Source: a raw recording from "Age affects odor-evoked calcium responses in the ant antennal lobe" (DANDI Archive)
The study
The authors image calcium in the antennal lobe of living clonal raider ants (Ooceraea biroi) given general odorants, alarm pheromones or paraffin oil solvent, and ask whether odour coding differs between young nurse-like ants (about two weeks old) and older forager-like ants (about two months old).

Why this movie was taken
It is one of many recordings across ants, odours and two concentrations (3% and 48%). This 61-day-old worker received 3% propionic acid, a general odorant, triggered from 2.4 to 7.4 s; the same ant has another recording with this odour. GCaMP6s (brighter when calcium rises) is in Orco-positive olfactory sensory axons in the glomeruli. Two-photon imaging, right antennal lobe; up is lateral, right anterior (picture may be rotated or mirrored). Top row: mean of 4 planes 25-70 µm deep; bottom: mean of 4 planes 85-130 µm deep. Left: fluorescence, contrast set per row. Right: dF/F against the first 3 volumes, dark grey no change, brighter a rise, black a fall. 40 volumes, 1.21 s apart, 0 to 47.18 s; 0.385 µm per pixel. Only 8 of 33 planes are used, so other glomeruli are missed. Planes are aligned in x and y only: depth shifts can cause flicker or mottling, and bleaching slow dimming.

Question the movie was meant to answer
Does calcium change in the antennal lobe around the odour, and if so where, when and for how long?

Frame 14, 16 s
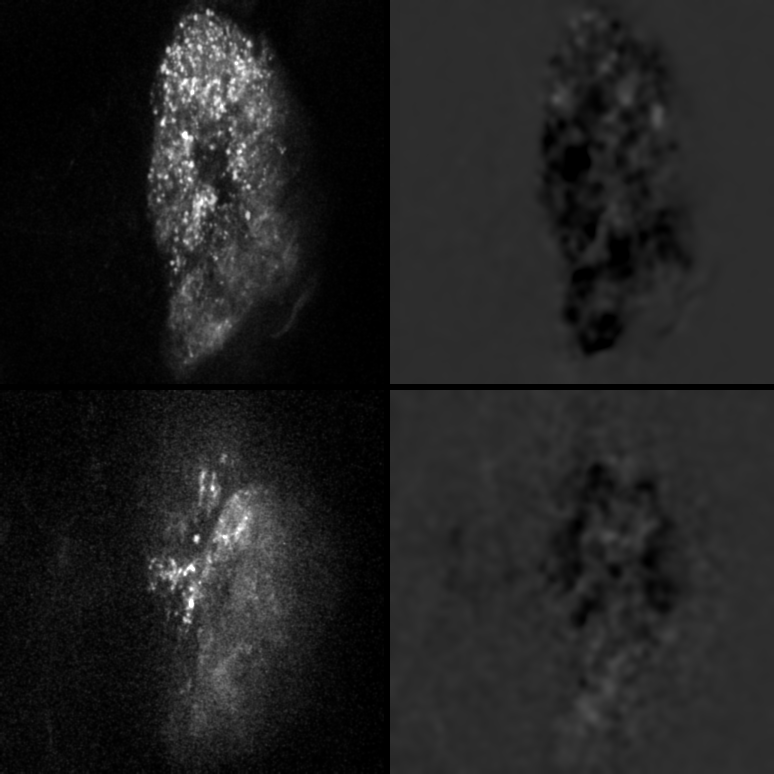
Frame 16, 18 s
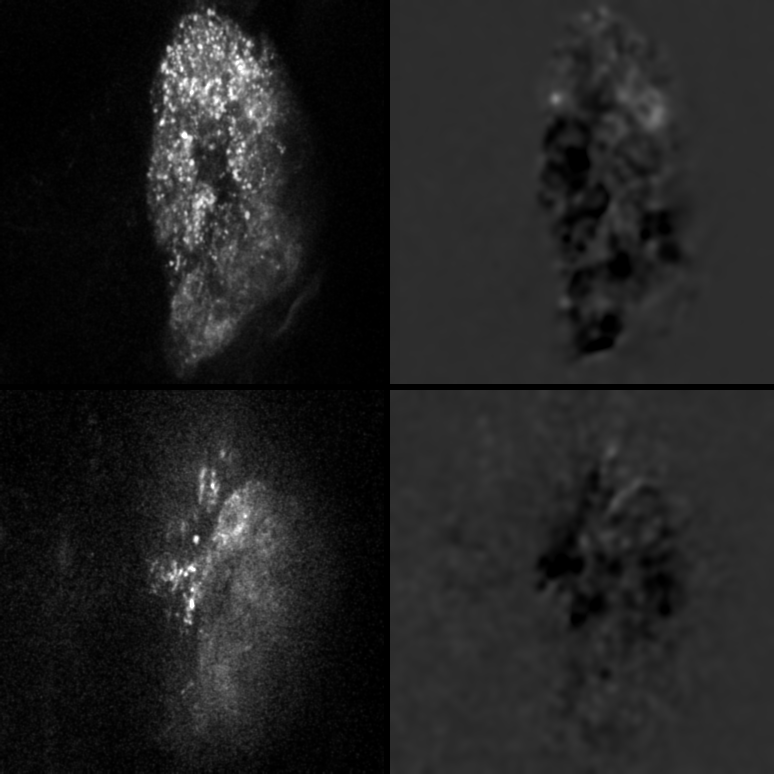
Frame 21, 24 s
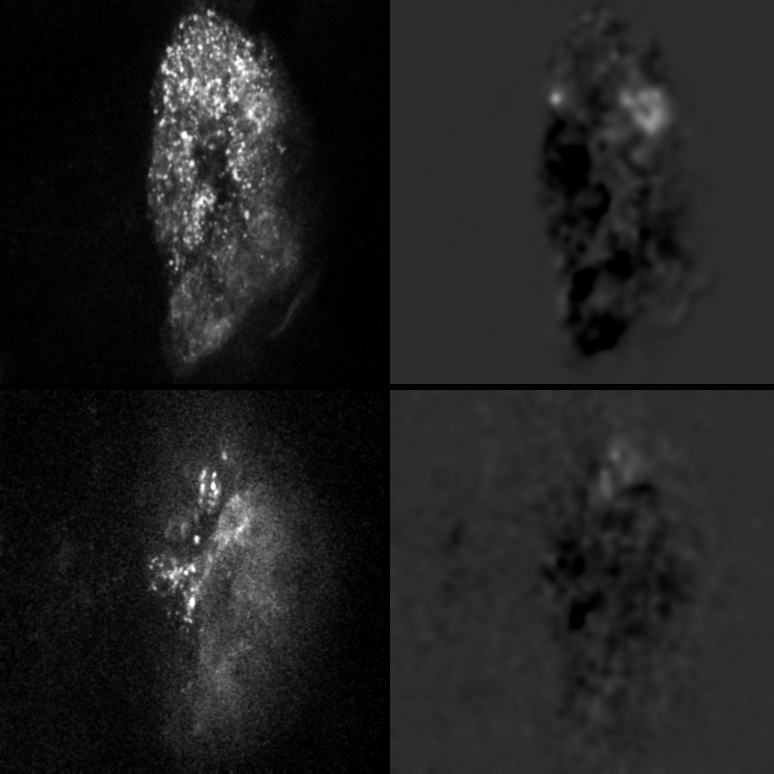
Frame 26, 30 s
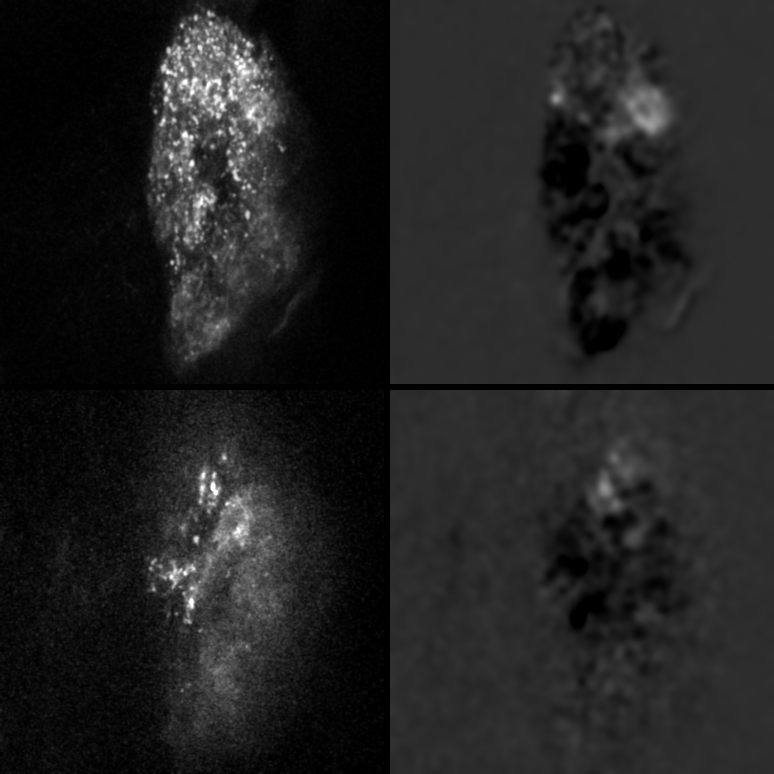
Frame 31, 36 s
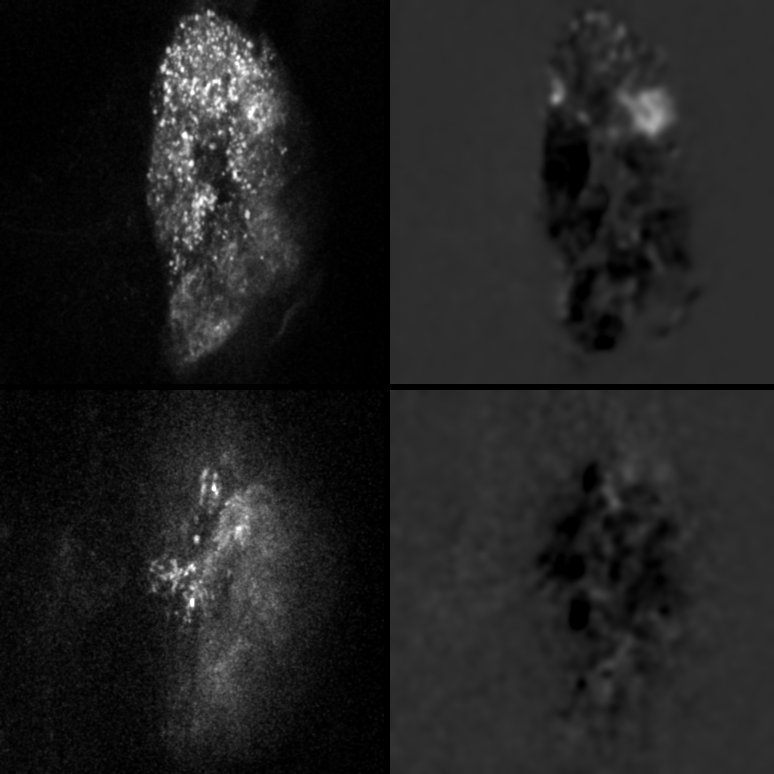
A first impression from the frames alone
One glomerulus slowly raises calcium seconds after the puff and stays raised to the end of the recording. Seen: a streak is clear by 13 s and becomes a ring by 18 s. The signal then grows through two plateaus (about 50% at 27-28 s, about 60% at 42 s per the notes) and is still raised at 47 s, 40 s after the 2.4-7.4 s trigger. Raw puncta brighten in place. Established: GCaMP6s decays within a few seconds, so a signal this long needs continuing calcium entry or a lasting optical change. Inference: the notes report the same place and timing in the repeat with this odour but not with ethylpyrazine, which favours a slow response to propionic acid. Possible causes are lingering acid, acidification of sensillum lymph, prolonged firing, or recurrent modulation at the terminals. A response that starts after odour offset is not what the background predicts.

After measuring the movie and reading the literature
A slow, late brightening in one glomerulus
In one old clonal raider ant, one small odour-processing unit slowly brightened in both recordings given propionic acid, reaching half its rise about 12 seconds after the trigger ended and staying bright to the end, but without a solvent recording we cannot be sure the odour caused it.

The limits come first. No solvent movie was offered, the third repeat and the other 25 planes were not available, and no odour measurement exists. The ethylpyrazine control is weaker than it looks: the view has shifted, and the local match to the main movie is at most 0.71, against 0.95 for the repeat. Odour causation is therefore likely but unproven.

What is seen is firm. In the main movie one shallow area about 16 µm wide stays at or below baseline until about 13-16 s, reaches half its rise at 19.4 s, peaks near +60% at about 42 s and is still +45% at 47 s, while its surround stays within 8%. In the repeat the same mapped place rises about 70% with the same half-time. So it occurs in 2 of 2 propionic acid trials of one ant. The start is less consistent: +10% is passed at 16.9-18.1 s in one trial and 10.9 s in the other. In ethylpyrazine no same-sized shallow disc within 30 px rises late.

Two findings count against a simple calcium reading. The area's fine pattern changes more than control discs do, and in the repeat the deep signal at that place falls 20-26%. Averaging four planes with no depth correction could turn movement into brightness. I think this unlikely, since the change is confined to one disc twice, but give it about 15%.

Is it merely late odour? In another ant, one deep region jumps at 6.0 s and a shallow one reaches half-maximum at 19.4-20.6 s in the same propionic acid trial. Slow and fast responses therefore coexist there, in 1 of 1 usable shallow recordings from other ants. I cannot say it is the same glomerulus. Trigger time is not odour time, so 'after odour offset' remains unproven.

My earlier view that all responses here stay high was wrong: only 5 of 26 other rising regions end at half their peak or more, though many of those are noise or movement. Persistence is thus not universal, and also not unique to this glomerulus.

The mechanism is untested: a slowly engaged receptor, lingering odour, rebound from inhibition and spontaneous activity all remain. A late surge in the ethylpyrazine trial shows that untimed activity occurs in this ant.

The source text describes no late response, and its frames 9-14 count could miss one, though its frames 6-40 area would not; figures were not viewable. Nearest is the fly, where Orco-positive axons show off and prolonged responses and acids sometimes give positive off responses. What is left as new is a repeatable slow, lasting rise in one ant: a new case of a known kind.

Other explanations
1. Slow depth drift bringing a brighter structure into focus (about 15%). For: parts of the lobe dim 10-25% over the same period, the pattern inside the area changes more than in control discs, and in the repeat trial the deep-plane signal at the same place falls 20-26%, as a structure moving upward could give, although the ring of the deep row was not compared. Against: confined to one disc in 2 of 2 trials, and the deep signal is roughly unchanged in the main movie (-11 to +1%). 
2. Spontaneous or state-driven activity, or carry-over between trials (about 10%). For: in this ant's ethylpyrazine trial a broad posterior surge begins at about 26.6 s with no recorded event, so late activity without a timed odour exists here; trial order is unknown. Against: the surge is abrupt, broad and elsewhere. 
3. Odour lag or lingering odour at the antenna. A common lag is excluded only for the other ant's trial. Lingering odour is not excluded and could explain the plateau; trigger time is not odour time. 
4. Rebound after inhibition. Has a fly precedent, but the early dip appears in 1 of 2 trials. 
5. Acid brightening GCaMP directly. Unlikely, since acid generally dims GCaMP (established knowledge); not tested.

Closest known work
Nearest: PMC5960692 (opened, passages and antennal lobe results). Drosophila Orco-positive axons show on, off and prolonged calcium responses (medians 25, 44, 27%); acetic and propanoic acid gave negative responses in some glomeruli, sometimes followed by positive off responses. Same: compartment, odour, responses after the stimulus. Different: fly; post-odour patterns not reproducible between trials; positive responses mostly back to baseline within 20 s. What is left as new: in an ant, one place rising slowly and staying up in 2 of 2 trials. 
PMC4735300 (opened, passages): methyl propionate gives tonic fly receptor firing for about 220 s. Same: lasting, receptor-specific. Different: spikes, esters; slow onset not described in the passages read. 
PMC11265976 (source, opened): same ants and odour; no late response described. 
PMC13733831 (opened, abstract only): spontaneous activity in developing O. biroi sensory neurons, not old adults. 
PMC3499765 (not opened; title and opening only): fly sensory neuron dynamics depend on receptor type. 
The authors' earlier study (their reference 18) was not available.

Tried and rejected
My first draft said every clear response stays high to the end. That came from regions hand-picked in part by late windows and is withdrawn. In a census of regions passing +35% in any 3-volume window, both slow areas of this ant end at 0.90 of peak, but only 5 of 26 other regions end at 0.5 or more. Many of the 26 are dim, moving or outside the lobe, and one large ethylpyrazine surge ends at 0.06-0.29, so the census is not a clean count of responses either; it does show that persistence is not universal. 
Also withdrawn: that ethylpyrazine absence is a firm control, given the changed view. 
In-plane drift, saturation and lobe-wide gain change were rejected as sole causes. The early dip and two plateaus were not robust. rec_16038355 shallow row was unusable (shifts up to 7.5 px, volumes 1-4). A small medial spot rises late in both propionic acid trials by about 77% and 33%, but its offset was searched for the largest rise, and ethylpyrazine gave 17% by the same search, so it is not counted. 
Could the processing make it? Averaging 4 planes and aligning only in x and y can turn a depth shift into a brightness change; using 8 of 33 planes stops me tracing one. Display contrast is fixed in each movie and I used the raw-intensity panels, so scaling and the dF/F panel are not the source.

